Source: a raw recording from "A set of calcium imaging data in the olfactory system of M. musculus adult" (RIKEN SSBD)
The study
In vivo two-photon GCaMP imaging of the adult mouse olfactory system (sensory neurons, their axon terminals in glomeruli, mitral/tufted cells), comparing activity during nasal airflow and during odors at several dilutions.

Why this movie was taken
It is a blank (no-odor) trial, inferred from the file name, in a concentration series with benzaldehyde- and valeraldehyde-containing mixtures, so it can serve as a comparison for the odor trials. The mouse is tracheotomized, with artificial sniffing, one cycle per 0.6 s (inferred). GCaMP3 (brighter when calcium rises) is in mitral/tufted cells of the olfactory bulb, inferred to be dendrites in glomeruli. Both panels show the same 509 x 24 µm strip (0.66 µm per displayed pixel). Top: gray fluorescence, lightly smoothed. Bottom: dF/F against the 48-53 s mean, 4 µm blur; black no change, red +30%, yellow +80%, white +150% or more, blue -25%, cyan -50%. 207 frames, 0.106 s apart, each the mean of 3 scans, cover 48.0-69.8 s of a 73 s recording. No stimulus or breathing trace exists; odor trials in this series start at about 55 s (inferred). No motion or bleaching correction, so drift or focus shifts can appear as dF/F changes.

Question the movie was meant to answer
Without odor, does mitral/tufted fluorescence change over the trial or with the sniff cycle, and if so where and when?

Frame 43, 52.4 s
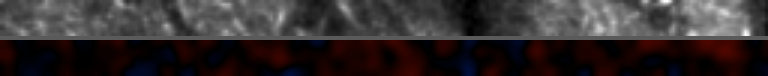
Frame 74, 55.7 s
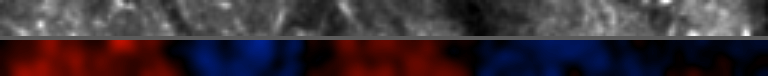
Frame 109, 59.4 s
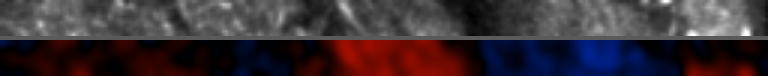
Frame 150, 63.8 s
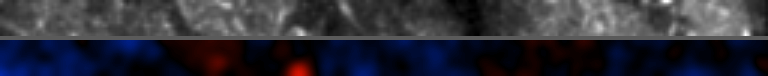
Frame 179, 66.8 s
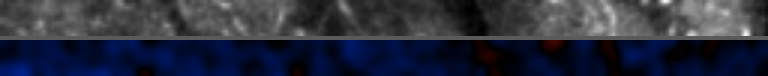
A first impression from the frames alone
A 6 s response without odor, confined to two glomerulus-sized groups and timed like the odor trials. Seen: from about 55.3 to 61.4 s these two groups rise to about +28 to +30%, on top of an ordinary sniff rhythm of about 4-6%, and their borders follow the seam and gap. The kymograph shows an abrupt start and a train of sniff-locked peaks that ends near 61.4 s. Background: odor trials in this series start at about 55 s. Inference: sensory axons of some receptor types were driven by a pressure or flow step, residual odor or valve air. If so, this blank is not silent, and the same groups' odor responses could be overestimated at high dilution. A spontaneous bout is possible but would have to coincide with the valve time.

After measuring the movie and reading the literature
Blank trial still drives two glomerulus-sized groups
In one recording labelled as having no odor, two of five measured patches in a mouse's smell-processing region lit up when odor is normally delivered, while the patch that responded strongly in all four odor recordings stayed silent, so the delivery itself may have stimulated the nose, though its cause was not tested.

The limits come first: this is one blank trial from one mouse, with no valve, flow or vapor record. The response can be measured; its cause cannot be tested here.

What is seen. Mitral/tufted dendrites follow the artificial sniff at about 5-7%. At 55.3-55.4 s, 2 of 5 measured groups leave that baseline: A (left end) and C (center) average +16% and +19% over 55.5-58.2 s, with peaks near +30% and nearly doubled sniff modulation. Pre-event sniffs vary by only 0.7-1.4%. Of the other three groups, B is flat, D falls and E rises slightly. C lasts to about 61.7 s; A fades by about 60 s. Motion is at most 0.15 px, and averaging or blurring could not make a seconds-long rise beside a flat neighbor.

Timing. Earliest odor responses start at 55.1-55.2 s in 4 of 4 odor trials, and in each at least one group steps down at 61.4-61.9 s. The blank matches that window roughly, not exactly: C's first sniff is +4%, against +24 to +26% in 4 of 4 odor trials. Chance agreement of both edges is small but not negligible, and the test is post hoc.

What it is not, probably. B reaches about +100% in 4 of 4 odor trials, 2 of them at 1:8100, but is flat in the blank. That argues against carry-over of these mixtures and against a mislabelled trial at these dilutions.

Cause, inferred. A cue that comes with delivery is the best account, about 70%, divided between chemical trace and flow step. I had leaned toward chemistry because C's sniff phase advanced. A fuller test undercuts that: D and E advance relative to B as C does, and C does not move relative to them. A shared shift fits a flow-timing change too.

Consequence. A's response at 1:8100 in 2 of 2 trials (10-11%) is no larger than in the blank (16.5%), so it cannot be credited to odor from these data. Subtracting the blank would also be wrong: in 4 of 4 odor trials A starts later and is weaker in the first three sniffs. Adaptation, drift between recordings or inhibition could all do this; at strong odor A later grows.

Prior work. The record has no paper text and the likely source was not found. The nearest opened paper, PMC6597857, already reports selective excitation and suppression by clean air. What remains new is one blank with a tonic, delivery-length change in some groups: a caution for this series. Repeated blanks with the valve still, switched to clean air, and switched to solvent, with flow and vapor sensors, would decide it.

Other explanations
1. Flow or pressure step (about 30%, counted above). For: shared phase advance in 3 of 5 groups, known mechanosensitivity. Against: B's sniff amplitude hardly changes (5.6 to 5.0%) and D falls. Untested: no flow trace.
2. Carry-over of the benzaldehyde or valeraldehyde mixtures (about 10%). For: odor lines adsorb odor. Against: B, strong at 1:8100 in 2 of 2, is flat. A component sparing B is not excluded, since mixture composition is unknown.
3. Spontaneous bout or state change (about 10%). For: one trial; the late small spot shows unsynchronised change too; C starts slowly. Against: both edges match the window; no other such bout in A or C within 48-70 s.
4. Mislabelled odor trial (about 8%). For: blank label is inferred. Against: B silent. A different odor or much higher dilution is not excluded.
5. Motion, focus or bleaching (about 2%). Against; opposite signs in neighboring groups.

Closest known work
Nearest: PMC6597857 (opened by keyword). Artificial inhalation, two-photon, mouse: 9.5% of superficial tufted cells (22/231) and 0/89 mitral cells respond to clean air; some are suppressed by it; transients just after odor are put down to incomplete clearance. Same: selective odor-free excitation and suppression. Left as new: in one blank, 2 of 5 dendrite groups change tonically over a delivery-length window.
PMC3027679 (opened by keyword): rat, deodorized airflow gives some mitral/tufted cells a respiratory pattern; authors invoke mechanosensitivity. Differs: electrophysiology, flow deliberately changed.
PMC4179545 (opened by keyword): commentary citing Grosmaitre 2007, about 50% of main-epithelium sensory neurons mechanosensitive.
PMC9352350 (opened by keyword): glomerular sensory-input maps with blank and solvent controls, delivery parts washed to limit contamination. Same: the problem is recognised. Whether glomeruli responded to those controls was not in the passages read.
PMC4585128, PMC5517565: seen in search only.

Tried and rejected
- Sniff-phase shift of C as evidence for a chemical cue: withdrawn, because D and E shift with C.
- Blank versus odor response maps: correlation 0.11 with Var 1:8100, -0.29 with Bz 1:8100, -0.9 with Bz 1:100 and 1:300. No shared map is shown; B and D dominate these values.
- Light spread from B as the source of A in odor trials: slow A-B correlation is 0.80 and 0.86 at 1:8100 (0.39, 0.59 at strong Bz), so some spread is possible there. Against: A's far part (x 15-80) behaves like its near part and starts later than B, falling in the first sniff.
- Absolute sniff phase: depends on assumed period, so only within-movie differences are used.
- Gray-panel amplitudes: differ from the color panel by display scaling; not used for percentages.
- "Odor responses overestimated at high dilution": simple subtraction fails, because A is smaller early with odor.
- Another blank (file 33): refused.

